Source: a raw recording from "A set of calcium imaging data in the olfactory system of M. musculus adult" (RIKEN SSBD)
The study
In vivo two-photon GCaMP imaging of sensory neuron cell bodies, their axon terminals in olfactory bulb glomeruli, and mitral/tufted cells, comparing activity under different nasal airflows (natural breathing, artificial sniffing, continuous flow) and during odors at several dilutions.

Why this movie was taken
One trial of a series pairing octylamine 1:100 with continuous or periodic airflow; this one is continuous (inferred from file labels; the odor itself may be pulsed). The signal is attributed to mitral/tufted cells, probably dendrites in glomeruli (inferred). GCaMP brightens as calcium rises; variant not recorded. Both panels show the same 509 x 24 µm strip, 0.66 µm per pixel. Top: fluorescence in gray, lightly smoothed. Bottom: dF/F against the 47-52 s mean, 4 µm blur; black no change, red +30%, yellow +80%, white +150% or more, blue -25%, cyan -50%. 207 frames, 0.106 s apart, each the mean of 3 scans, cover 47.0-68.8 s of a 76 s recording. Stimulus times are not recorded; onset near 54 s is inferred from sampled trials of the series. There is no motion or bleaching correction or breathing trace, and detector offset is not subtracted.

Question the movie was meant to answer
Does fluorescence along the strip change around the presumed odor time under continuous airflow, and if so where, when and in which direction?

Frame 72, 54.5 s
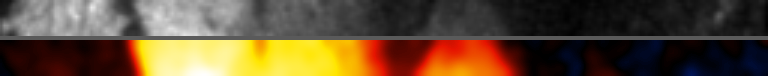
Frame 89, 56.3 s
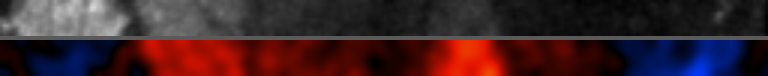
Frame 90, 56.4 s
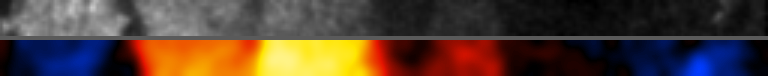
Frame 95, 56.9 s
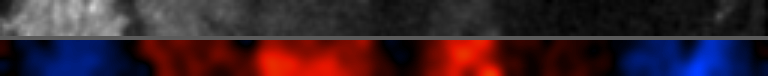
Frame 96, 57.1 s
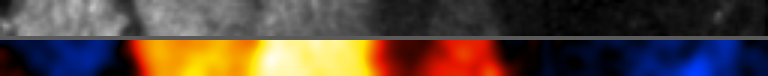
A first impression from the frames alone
Recruitment order changes after the first burst and then stays fixed. Seen: at 54.5 s the neighbour is already the strongest (about 100-140%), the third glomerulus is near 80% and the patch is rising with them. In later onsets (56.4, 57.1, 58.2, 58.9, 60.0 s) the third glomerulus is far ahead and the patch is still falling or flat. Notes give a first interval of 0.7 s and 0.6 s afterwards. Inference: a fixed latency per receptor does not explain the first cycle. The first delivery may set up adaptation, presynaptic inhibition or residual calcium that delays the neighbour and patch, or speeds the third glomerulus. If order carries odor identity, the code would change after one cycle.

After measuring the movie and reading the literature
First odor burst compresses timing; order stays unchanged
When octylamine arrives under continuous airflow, three neighbouring patches of the mouse smell center light up in the same order in all 20 bursts of two recordings, but on the first burst they start closer together than on the later ones.

The tests that would settle the cause cannot be run: the files hold no valve, airflow or odor-concentration trace and no unaveraged scans. What follows is about timing only.

The movie shows ten calcium bursts about 0.6 s apart during octylamine. The first reader saw three regions rise together at 54.5 s with the neighbour brightest, then saw the third glomerulus jump ahead, and inferred that recruitment order switches after the first burst.

The frames were read correctly; the order was not. The neighbour is brightest in the colour panel, but at that frame the third glomerulus has completed 75% of its own rise, the neighbour 62% and the patch 32%. By half-rise time the order third glomerulus, neighbour, patch holds in 20 of 20 bursts of the two continuous-airflow trials. The same measurement recovers an imposed reversal. The finding's own refutation test is met. The left glomerulus is excluded: it swaps with the patch in some bursts.

What changes is spacing. The neighbour trails by 15 ms in cycle 1 and about 47 later, the patch by 64 and then 100; the second continuous trial gives 11 to 44 and 34 to 100. Constant-lag trains with realistic tails, saturation, noise and three-scan averaging never reproduce this in 1,500 runs per trial. Gamma and region size change little, and the strip is still to within 0.11 um.

Results against: the neighbour is as early in cycle 2 as in cycle 1 in the main movie. Under periodic airflow the neighbour's compression is not significant in either trial, the patch's is clear in one and borderline in the other, and the neighbour leads by up to 24 ms in 3 of 20 bursts, close to sampling scatter.

All regions also fire early in cycle 1 against the later rhythm, by 56-157 ms across the four trials, which is the reader's longer first interval. Adaptation after the first pulse may delay each glomerulus by its own amount; mitral/tufted spikes are known to be delayed by repeated sniffs (PMC4672005). Or the first delivery may be earlier, steeper or stronger; the third glomerulus losing no amplitude fits this as well. I favour adaptation only slightly (inference). Presynaptic inhibition is untested.

The idea that the odor code reorders after one cycle is not supported. This is an ordinary first-pulse latency effect; what is left as new is seeing spacing stretch while rank holds, in two trials of one strip. The likely source paper could not be opened and may already plot it.

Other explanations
1) Delivery: first pulse earlier, steeper or more concentrated, about 40%. For: all regions advance together by 56-157 ms in all 4 trials, and G3 keeps its amplitude. A pure time offset cannot change lags between regions; a steeper pulse could. The test needed, a valve or odor-concentration trace, cannot be run on these files.
2) Measurement bias (residual calcium, saturation, 0.106 s frames, gamma), about 5% for the two continuous trials: 0 of 1,500 null runs, same result with gamma 0.8-1.3. For G2 in the periodic trials it remains sufficient (p 0.10-0.18).
3) A true order switch among G2, G3 and G4 after cycle 1 under continuous airflow (first reader), about 2%: 20 of 20 bursts against.
4) G2/G3 swap in early cycles of periodic airflow: 3 of 20 bursts, cycles 1-2 only; values of -5 to -24 ms are within or close to frame-phase scatter (1st percentile -10 to -19 ms), and the G3 baseline oscillates (SD about 25%). Cannot tell.
5) Motion along or across the strip: excluded as the cause at the 0.11 um level. Focus change was not tested.

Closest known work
Nearest: PMC4672005 (opened in part). Mitral/tufted spikes in awake mice change from the first to the seventh sniff as if the odor were diluted; excitatory responses are delayed (median 4.1 ms; sharp responses 15.3 ms by cross-correlation, 23.9 ms directly). Same: repeated sampling delays responses by differing amounts. Differs: single units, natural sniffing, no simultaneous lag between glomeruli, smaller shifts. Left as new: several glomerular regions timed together, with spacing stretching while rank holds, in 2 continuous-airflow trials.
PMC12236928 (passages read): GCaMP onset ranks of glomeruli and their changes with concentration; concentration, not pulse number.
PMC6325545 (passages read): latency differs with sniff duration, later ones more; no pulse-number effect in the passages read.
PMC6597857 (passages read): cell-type latencies with artificial inhalation at 0.25 Hz, chosen to minimise adaptation.
PMC6397951 (abstract only): glomerulus-specific onset latencies in juxtaglomerular cells.
PMC6397952 (abstract only): responses to concentration change across inhalations.

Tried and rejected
Colour-panel brightness as a measure of order: amplitude on a nonlinear scale. G1 in cycle 2 of the periodic movies: half-rise near -570 ms is a picking failure. Rise and decay constants of the fit are poorly constrained, so only half-rise times were used; very large rise constants were capped at 600 ms in the simulations. 'Cycle 1 has the shortest lag of all ten' is not general: at standard settings it holds for G4 in 4 of 4 trials, but in Oca_8 it fails for G4 with a narrower region or gamma 1.3; for G2 it holds in 2 of 4. The fraction of G2 and G4 rise at G3's 75% point is noisy with frame phase. A first motion script failed and was rerun. Unaveraged 35 ms scans and the first 47 s are not available.

